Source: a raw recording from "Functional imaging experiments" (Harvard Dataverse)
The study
Two-photon imaging of 27 tethered flies, each with one mushroom body output neuron type labelled (MBON03, MBON04 or MBON22). Each fly had five 5-min trials: alone, before, during, and 1 h and 2 h after a second fly entered the arena. The collection allows activity to be compared across social conditions and between single- and group-housed flies; the alone trial is each fly's control.

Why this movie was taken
It is trial 2 ("before") of one head-fixed adult female on an air-supported ball, inferred to be group-housed; the second fly is in a waiting room, out of sight. MBON04 (MBON-beta'2mp-bilateral) neurites express GCaMP6s and tdTomato. Three panels show one field: top, green, GCaMP6s (calcium); middle, GCaMP6s dF/F, black (0 or less) to pale yellow (5.5 or more), F0 being each pixel's 20th percentile in this movie; bottom, magenta, tdTomato, calcium-insensitive. Single plane, 0.311 µm/pixel, orientation unknown; 300 frames, 1.00 s apart, each the mean of 8 raw frames, aligned on tdTomato and smoothed. Edges exposed by alignment are filled by reflection. No timed stimulus; walking not shown. Drift, deformation and bleaching are uncorrected, so changes shared with tdTomato may not be calcium. The authors excluded the first minute because laser onset appeared to affect fluorescence.

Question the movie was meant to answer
Does GCaMP6s signal in MBON04 neurites change over the trial independently of tdTomato, and if so when and where?

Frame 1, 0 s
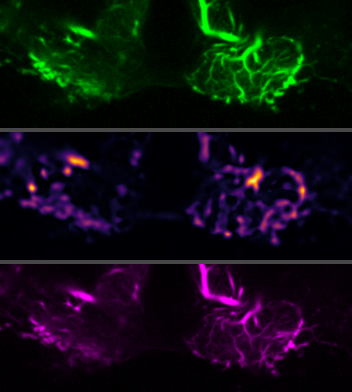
MBON04 is a mushroom body output neuron. Kenyon cells, which encode odours and other cues sparsely, synapse onto its dendrites in the β'2mp compartment, and local dopamine adjusts those synapses with experience. Other work describes MBON04 as glutamatergic and links output neurons of this region to avoidance, arousal and choice. Because calcium enters neurites during synaptic drive and spiking, GCaMP6s reports activity with roughly one-second smoothing, while tdTomato reports how much neurite lies in the plane. With the second fly hidden, this trial tests the neuron's spontaneous activity before the encounter.

MBON04 neurites form an arbor on each side of the midline, with a faint process crossing between them. One arbor is cut favourably, showing a thick neurite, a forking trunk and fine branches ending in a bright, knobby rim; the other is probably sectioned more obliquely. One plane cannot separate dendrite from axon here.

Both arbors start above their own baseline: dF/F is highest in the forking trunk, part of the outer rim and the opposite side's thick neurite segment, and moderate in many finer branches. This may be real calcium, but laser onset or tissue shifting could also produce it, since tdTomato is bright in many of the same neurites. Only later frames can separate these.

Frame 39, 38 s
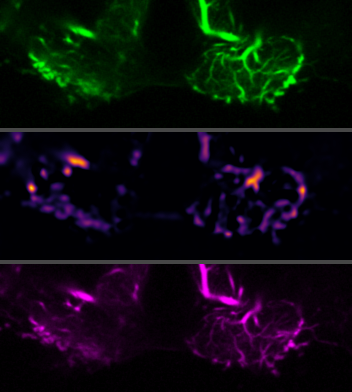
MBON04's calcium signal falls in two steps here, with a partial recovery between them. GCaMP6s relative to tdTomato drops by about 10% in the thin neurites of both arbors by 15 to 20 s, climbs most of the way back toward its starting level by 31 s on the more oblique side and less fully in the well-cut arbor, then falls again from 33 s and stays low to 38 s. tdTomato is not steady: the fine branches lose about 13% of it against 25% of their GCaMP6s, so roughly half of the visible fading is shared and need not be calcium. The dimming of the forking trunk and opposite thick segment by 38 s is also largely matched in tdTomato, so it is mostly tissue shift. Early and late moments with nearly the same anatomy still differ in GCaMP6s, so movement alone does not explain the fine-branch loss. Synaptic drive could be falling, or laser onset could be responsible; steady bleaching would not allow the recovery. All of this lies within the minute the authors excluded.

The hot spots keep their shape and position, unlike a series of brief local bursts. Since F0 comes from the whole movie, their high values mean those pixels are much dimmer at other times, either because calcium falls or because those neurites later leave the plane. They probably do not mark sites of especially strong activity now; later tdTomato should help decide.

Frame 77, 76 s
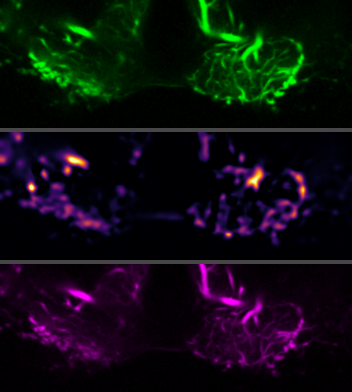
MBON04's calcium now switches between two levels in both arbors. In the thin neurites, GCaMP6s relative to tdTomato climbs by about 10% within two to three seconds at 41 to 43 s, holds until about 58 s, drops over two seconds, stays low from 60 to 74 s, then climbs by a similar amount to 76 s. The fine branches, outer rim and faint crossing process all gain more GCaMP6s than tdTomato, and moments with nearly identical anatomy still differ, so movement does not explain the change. Repeated recovery also rules out steady bleaching. The first rise falls within the excluded minute; the fall at 59 to 60 s straddles its end, and the second rise lies outside it.

Not every brightening is calcium. The forking trunk and opposite thick segment brighten about as much in tdTomato as in GCaMP6s at both rises, so their stronger dF/F is mostly tissue moving in depth.

The thin neurites rise almost everywhere at once, which suggests a change in the cells' overall activity more than separate local inputs. Each hemisphere has one MBON04, with sparse β'2mp dendrites and dense axons to both sides (PMC4273437), so either cell's spiking, or drive common to the pair, could link the two arbors. Changes in arousal or walking might supply that drive, as glutamatergic neurons become broadly more active during walking bouts in other work (PMC10168698), but neither is shown here.

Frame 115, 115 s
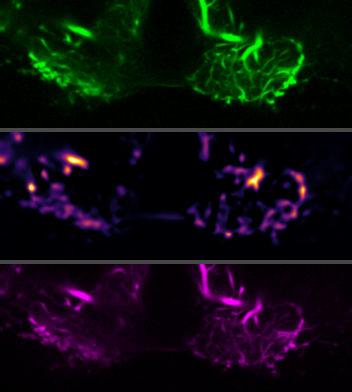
MBON04 holds the raised calcium level it reached at the start of this interval until about 97 s, then loses and regains part of it. GCaMP6s relative to tdTomato sinks by about 6% in the thin neurites of both arbors by 105 to 106 s, jumps back within two seconds at about 108 s, and eases again by 115 s. A plateau lasting some 20 s suggests sustained drive while the fly is effectively alone, although GCaMP6s cannot give the firing rate.

The dip in dF/F at 109 s is not a pause in firing. The forking trunk and opposite thick segment dim then, but tdTomato dims there at least as much, so these neurites have partly left the plane. In the thin neurites, calcium is actually higher at 109 s than a few seconds before. Tissue shift and a calcium rise therefore overlap at this moment and pull the dF/F map in opposite directions.

The hot spots have stayed far above F0 in nearly every frame seen so far, so their low baseline must come mainly from later in the trial. A large drop should follow, and tdTomato will show whether those neurites leave the plane.

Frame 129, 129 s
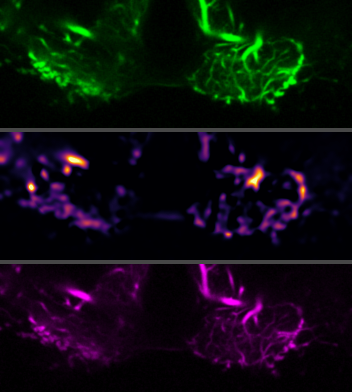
MBON04's calcium changes little here. In the thin neurites of both arbors, GCaMP6s relative to tdTomato drifts down by about 3% to 125 s and is back, slightly above its 115 s level, by 129 s, which is close to the size of second-to-second scatter and too small to call a pause or a burst.

The tissue itself is less quiet. The forking trunk dims by about a tenth around 122 s, stays dim to 126 s and is bright again by 128 s, and its tdTomato follows the same course, so the sag is a small excursion in depth. The thick vertical neurite does the reverse at 128 s, fading as the trunk returns. The lack of net GCaMP6s loss relative to tdTomato over 14 s makes rapid ongoing bleaching unlikely. The neuron is probably under steady drive, or has stable resting calcium; GCaMP6s alone cannot separate these.

The drop implied by the hot spots' low F0 has not yet come.

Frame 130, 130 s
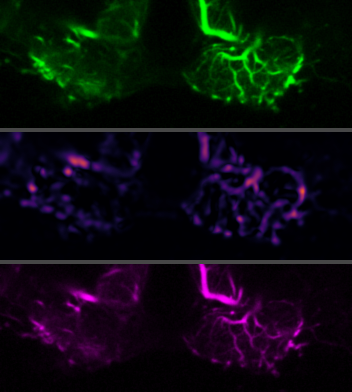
MBON04's neurites shift abruptly through the imaging plane within one second, so the sudden loss of dF/F from the old hot spots is mostly movement, not a fall in calcium. tdTomato and GCaMP6s show the same change in anatomy: the upper forking trunk fades, a branching tree below it comes into view, the thick neurite becomes more continuous, and the crossing process nearly vanishes. The opposite arbor also changes its cut, so the brain as a whole probably moved in depth. A body movement by the fly could do this, but none is shown.

This supports the expectation that the hot spots' low F0 comes at least partly from neurites leaving the plane, provided the new position lasts. dF/F now spreads moderately along the newly visible branches. That need not mean they became active, because their F0 includes the earlier period when they were out of plane. Any calcium change at this moment is hidden by the shift; a later GCaMP6s change over steady tdTomato would be better evidence.

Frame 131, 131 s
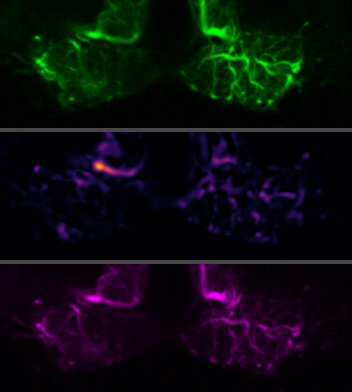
MBON04's neurites are still moving through the imaging plane, so 130 s was a point in transit, not a new resting position. Within another second, tdTomato and GCaMP6s again change together. On the more oblique side, the thick segment now continues as a curved process toward the midline. In the well-cut arbor, the vertical neurite thins, small loops appear at the end of its horizontal part, and a different set of branches reaches the outer rim.

The strongest dF/F now lies along the newly exposed curved process, but tdTomato brightens there too. This is therefore best read as a neurite entering pixels that are often dark, with a low F0, and not as a local calcium burst. Both arbors change their cut at once, which fits continued movement of the whole brain, perhaps from the fly straining or shifting posture, though its behaviour is not shown. A modest calcium change could be hidden beneath this, but nothing here requires one.

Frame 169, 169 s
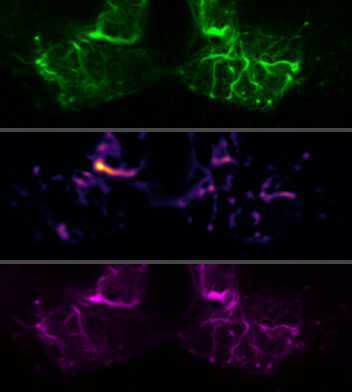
MBON04's neurites settle into a new cut almost at once and stay there. Between 131 and 132 s the vertical neurite of the well-cut arbor fades by more than a third and the branches below it rearrange, in GCaMP6s and tdTomato alike; after that the anatomy hardly changes apart from a brief shift near 147 s. The whole displacement therefore took about three seconds. The faint, widespread dF/F seen at 131 s is lost in its last step and cannot be assigned to calcium.

Calcium then varies modestly. In the thin neurites of both arbors, GCaMP6s relative to tdTomato is lowest at 144 to 148 s, then rises by roughly 6% and stays there from about 159 to 167 s. The same difference appears between moments with matching anatomy, so it is probably a small shared rise in activity. It spreads through most of the thin branches and is too gradual to be a burst.

The lasting new position largely explains the early hot spots: their low F0 probably reflects neurites now out of plane. The curved process is the reverse case, bright now over pixels that were dark before 130 s. Because different neurites are sampled, activity levels before and after the shift cannot be compared directly.

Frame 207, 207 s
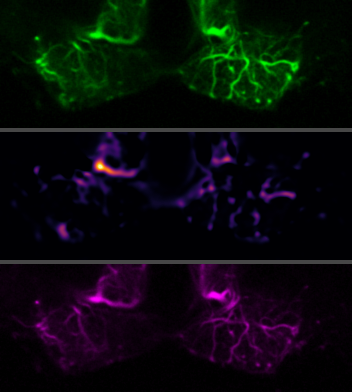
MBON04's calcium fluctuates here without a lasting change. GCaMP6s relative to tdTomato sags by about 5% in the thin neurites of the well-cut arbor near 172 to 175 s, then at 184 to 186 s rises by roughly 10% there and by about 5% on the opposite side. The raised level lasts until about 193 s, is partly regained near 199 s, falls on both sides to a low at 205 to 206 s, and turns up sharply at 207 s. The plane is stable throughout, and moments with matching anatomy differ in GCaMP6s, so these are probably small shared changes in activity. The midline crossing also brightens at 188 s by far more in GCaMP6s than in tdTomato. The curved process does not help, since it changes equally in both markers. The rise is stronger in the well-cut arbor, perhaps because more thin neurite lies in focus there.

Many thick branches of the well-cut arbor are bright in GCaMP6s yet near zero in dF/F. They are probably not silent: their current fluorescence simply lies close to their own F0. The map still mostly marks which pixels gained neurite at the shift, so it understates the shared fluctuation in thin branches. With the second fly still hidden, these changes are spontaneous as far as the movie shows.

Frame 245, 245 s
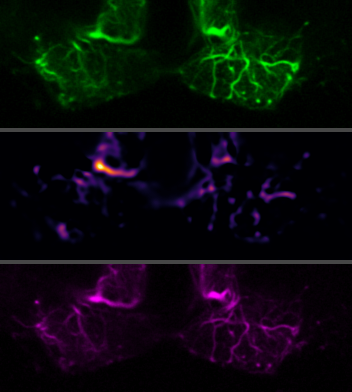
MBON04's calcium rises and falls twice here while the brain also moves in depth. GCaMP6s relative to tdTomato is high in the thin neurites of both arbors from 208 to 216 s, falls by about 5% on the oblique side and 10% in the well-cut arbor by 221 s, stays low to 225 s and recovers by 228 s. A second low at 236 to 240 s is also shared, and has recovered by 245 s.

The dip in dF/F near 220 s is a mixture of two events. The curved process dims equally in GCaMP6s and tdTomato, while the vertical neurite above the well-cut arbor brightens by about a third in both, so part of the dip is a reversible movement in depth. The thin branches lose GCaMP6s beyond that: at 231 s the brain is back in nearly the same plane as at 223 s, yet their calcium signal is higher. A fall in shared drive to MBON04 is the likeliest cause, though the movement and the fall may both reflect a change in the fly's behaviour, which is not shown.

The full recovery, and the lack of net loss over 38 s, argue against substantial GCaMP6s bleaching at this stage.

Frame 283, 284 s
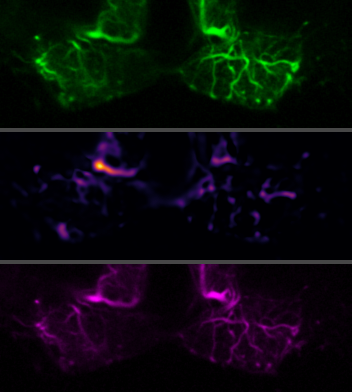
MBON04's calcium is mostly raised over this interval, with short dips. In the thin neurites, GCaMP6s relative to tdTomato climbs to a plateau on both sides at about 250 to 256 s, dips at 258 s, recovers by 260 s, dips again near 265 s, and then stays high in the well-cut arbor to about 276 s, several percent above its level at 245 s. The oblique arbor follows the first rise but gains little in the last one, so the two sides are not perfectly locked. By 284 s the well-cut arbor has given up most of the gain. These are small, slow shifts, without the abrupt, large transient expected of a burst.

The dimming of the curved process at 264 and 284 s is a different matter. tdTomato dims there by the same few percent, and at both times the vertical neurite above the well-cut arbor brightens in both markers, so these are slight movements in depth.

Near the end of the trial MBON04 therefore still fluctuates spontaneously in its thin neurites. In the thick processes that dominate the dF/F map, movement hides it.

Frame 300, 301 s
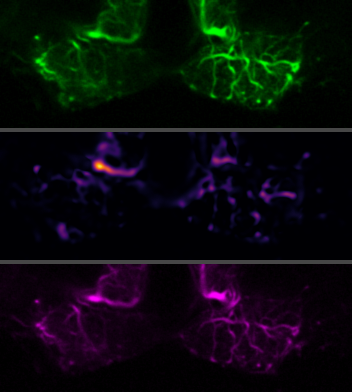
MBON04 ends the trial with one more fall and recovery of calcium shared by both arbors. In the thin neurites, GCaMP6s relative to tdTomato is high at 285 to 287 s, falls by 7 to 10% by 292 to 298 s, and climbs back within about two seconds at 299 to 301 s. Moments with matching anatomy show the same difference, so the fall is probably a real drop in activity.

Movement masks it in the dF/F map. Around 291 to 292 s the curved process and midline crossing look stronger while the vertical neurite fades, but tdTomato does the same in each, so the plane has shifted slightly; calcium in the thin branches is low at that time. By 301 s the vertical neurite has returned and the crossing is a little fainter, again in both markers.

Over the whole trial, the largest GCaMP6s change, from 130 to 132 s, was shared with tdTomato and was movement. Beneath it MBON04 shows repeated bilateral shifts of roughly 5 to 15% in its thin neurites, several lasting 10 to 20 s, before and after the displacement and well beyond the excluded minute. Before the encounter its activity is therefore unsteady at a low amplitude, with no large burst.

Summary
MBON04 neurites receive Kenyon cell input in β'2mp, and local dopamine tunes that input. Each hemisphere has one such neuron, with sparse β'2mp dendrites and dense axons to both sides (PMC4273437). GCaMP6s reports their calcium, and tdTomato shows which neurites lie in the plane. Two things happen. The brain shifts in depth from 130 to 132 s, and both markers then show different neurites for the rest of the trial. Separately, calcium in the thin neurites of both arbors moves between higher and lower levels: it falls early, with a partial recovery near 31 s, is low until 40 s, high at 43 to 58 s, low at 60 to 74 s, high at 76 to 97 s, and up again after a step at 108 s. After the shift it is lowest near 144 to 148, 205, 221 to 225, 236 to 240 and 292 to 298 s, with higher levels between.

The brightest spots of the dF/F map mislead. They mark pixels that neurites left or entered at the shift, and the smaller swings of the trunk, thick segment and curved process are mostly shared with tdTomato. The anatomy at 131 s is nearly revisited at 231 and 301 s but differs more at 207 s, so the brain moves between nearby positions.

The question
Yes, modestly. GCaMP6s relative to tdTomato changes by about 5 to 15%, in fine branches, rim and midline crossing, on both sides together (correlation between arbors 0.88 before the shift and 0.73 after). Many changes take 1 to 3 s, and several levels last 10 to 20 s. They persist between moments with matching anatomy, do not follow the size of brain movement, and several lie beyond the minute the authors excluded (the rise at 74 to 76 s, the step at 108 s, and those after the shift). They are probably calcium; a pH effect on GCaMP6s cannot be excluded. The first 40 s are less certain, because the same fly's alone trial also starts with a fall of about 6%, as laser onset would produce. The largest change, at 130 to 132 s, is movement. There is no large burst, and levels before and after the shift cannot be compared.

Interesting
First, both arbors change level together in steps lasting many seconds. This suggests drive common to the pair, or axons that carry each cell's activity to both sides. Walking state is a candidate, since glutamatergic neurons are broadly more active during walking bouts in other work (PMC10168698). Bilateral fluctuations of a few percent occur in all five of this fly's trials, smallest when alone, so they do not depend on the waiting fly. I am fairly sure of the fluctuations, not of their cause. Aligning them to ball motion, and silencing one MBON04, would test it.

Second, the brain jumps to a new depth in about three seconds and stays there, with brief partial returns. Sudden changes of plane also occur in this fly's during and 1 h trials. Posture, proboscis or gut movement could do this. Synchronized video of the body and proboscis could identify it.

Third, fine branches and rim are brighter relative to the thickest neurites in GCaMP6s than in tdTomato, by roughly half or more, at 0 s. Resting calcium could be higher there, or the two proteins could distribute differently; clipped display values in the thickest neurites contribute but do not account for all of it. Confidence is low. Measuring raw ratios, then repeating with calcium-free saline or lifetime-based calcium imaging, would separate these.

